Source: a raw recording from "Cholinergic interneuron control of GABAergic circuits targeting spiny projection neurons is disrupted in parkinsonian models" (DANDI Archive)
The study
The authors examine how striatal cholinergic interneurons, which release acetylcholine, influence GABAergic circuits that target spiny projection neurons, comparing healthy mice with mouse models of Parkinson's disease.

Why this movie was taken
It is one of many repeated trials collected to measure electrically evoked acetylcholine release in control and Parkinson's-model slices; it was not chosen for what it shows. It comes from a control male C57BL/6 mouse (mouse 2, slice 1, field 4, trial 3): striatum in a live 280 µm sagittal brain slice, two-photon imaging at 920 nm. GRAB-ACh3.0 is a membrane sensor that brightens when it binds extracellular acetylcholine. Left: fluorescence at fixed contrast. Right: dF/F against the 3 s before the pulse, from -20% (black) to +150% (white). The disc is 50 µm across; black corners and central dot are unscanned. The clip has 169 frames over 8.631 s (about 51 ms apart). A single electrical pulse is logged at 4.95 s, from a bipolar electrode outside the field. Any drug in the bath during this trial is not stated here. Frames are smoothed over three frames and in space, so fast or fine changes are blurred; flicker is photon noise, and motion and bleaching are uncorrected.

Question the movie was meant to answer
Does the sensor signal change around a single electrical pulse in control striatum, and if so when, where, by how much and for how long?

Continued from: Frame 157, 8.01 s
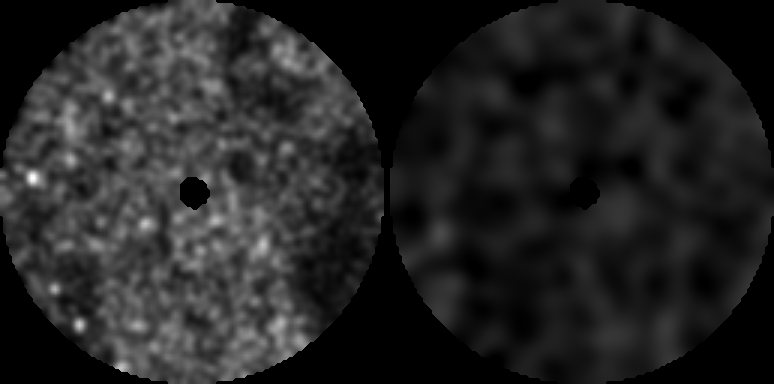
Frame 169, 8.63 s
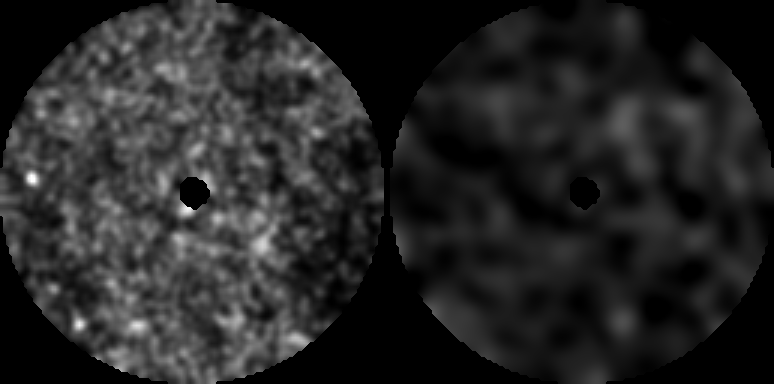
The striatal neuropil stays at rest to the end of the trial, 3.7 s after the pulse, with no second coordinated acetylcholine rise. The sensor's average level lifts slightly at 8.12 s and slips back, ending about 2% below where it stood just before the pulse. A slow slide of this size fits continued bleaching better than a late undershoot.

At 8.63 s, patches brighten between the centre and the upper-edge hollow, and dips deepen elsewhere. Broad release should not do both, and the last frame probably has fewer neighbours to average, leaving more noise. A small spontaneous release cannot be ruled out, because no later frame shows whether the patches fade in place.

Across the trial, the pulse evoked one brief, nearly field-wide acetylcholine signal. It peaked at 4.98-5.03 s, about 46% above the level just before the pulse on average, lost about two thirds of that within 0.3 s of the pulse, was close to baseline by 0.5-0.7 s and gone by about 1 s. Synchronous release from cholinergic axons, rapid clearance and sensor unbinding probably explain this course, but a single trial with unstated bath conditions cannot separate their contributions.

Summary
Cholinergic interneurons are sparse, but their dense axons supply most striatal neuropil with acetylcholine, which diffusion and acetylcholinesterase quickly remove. GRAB-ACh3.0 reports the acetylcholine that reaches the membranes of sensor-expressing cells. From 0 to about 4.83 s the tissue showed no coordinated release, only small, short-lived dF/F patches that behave like smoothed photon noise. The whole field dimmed slowly, from about 9% above the reference at the start to 3-4% by 1.2 s and about 1.5% below it just before the pulse, probably by bleaching. A faint central lift at 4.88 s was probably carried backward by smoothing. The signal reached about 50% dF/F near the field centre at 4.93 s and roughly 30-70% across sensor-rich neuropil at 4.98-5.03 s, when the field average peaked at about 45%, as expected if the pulse made many axons release together. The average fell to about 32% by 5.09 s, 13% by 5.24 s and 7% by 5.34 s. A remnant of about 3% above the pre-pulse level lasted to about 5.85 s and was gone by 6.0 s. No second rise or clear undershoot followed by 8.63 s.

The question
Yes: the sensor signal rises around the single pulse. The rise is first suspected at 4.88 s, clear at 4.93 s and maximal at 4.98-5.03 s. It covers nearly the whole field: about 95% of it exceeds 10% dF/F at 4.98 s, and even the sensor-poor flank brightens, though less. The field average rises about 46% above the level just before the pulse, halves about 0.2 s after the pulse, and returns by about 1 s; the decay time constant is about 0.17 s. The centre rises and falls before the rim, but four other control slices from this study show the same centre-first rise, so scan timing is a better explanation than a wave. Smoothing blurs onset and probably lowers the peak. Those four controls, one trial each, also responded, with peaks of about 19-77%, so this trial is not unusual, but one trial with unstated bath conditions cannot show its own reproducibility.

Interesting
1. Acetylcholine reaches sensor almost everywhere in sensor-rich neuropil, without a resolvable point source. Modelling suggests that acetylcholine acts only within micrometres of each site (PMC8878708), so many dense sites seem likelier than long-range diffusion, and spatial smoothing would hide single ones. I am confident of the breadth but less so of its cause. Weaker pulses, faster unsmoothed scans and repeated trials could reveal recurring hot spots; tetrodotoxin would test dependence on axonal spikes.

2. The signal loses about two thirds of its peak within 0.3 s of the pulse. Sensor unbinding and acetylcholine removal could both set this. In other striatal slices an acetylcholinesterase-inhibiting drug prolonged the GRAB-ACh3.0 signal without changing its single-pulse peak (PMC13449880), so clearance matters, but the sensor may still limit the normal decay. My confidence in either is low. Comparing this decay with sensor off-kinetics after rapid acetylcholine removal would separate them.

3. No clear undershoot follows, although cholinergic neurons can pause after synchronous activation. After 6 s the signal sits at its pre-pulse level and then declines only slowly, as bleaching would do. Tonic acetylcholine may be too low to see, or the pause absent or hidden by sensor decay, noise and drift. My confidence is low. Averaged trials, scopolamine to reveal tonic sensor occupancy, and simultaneous recordings from cholinergic interneurons would test this.

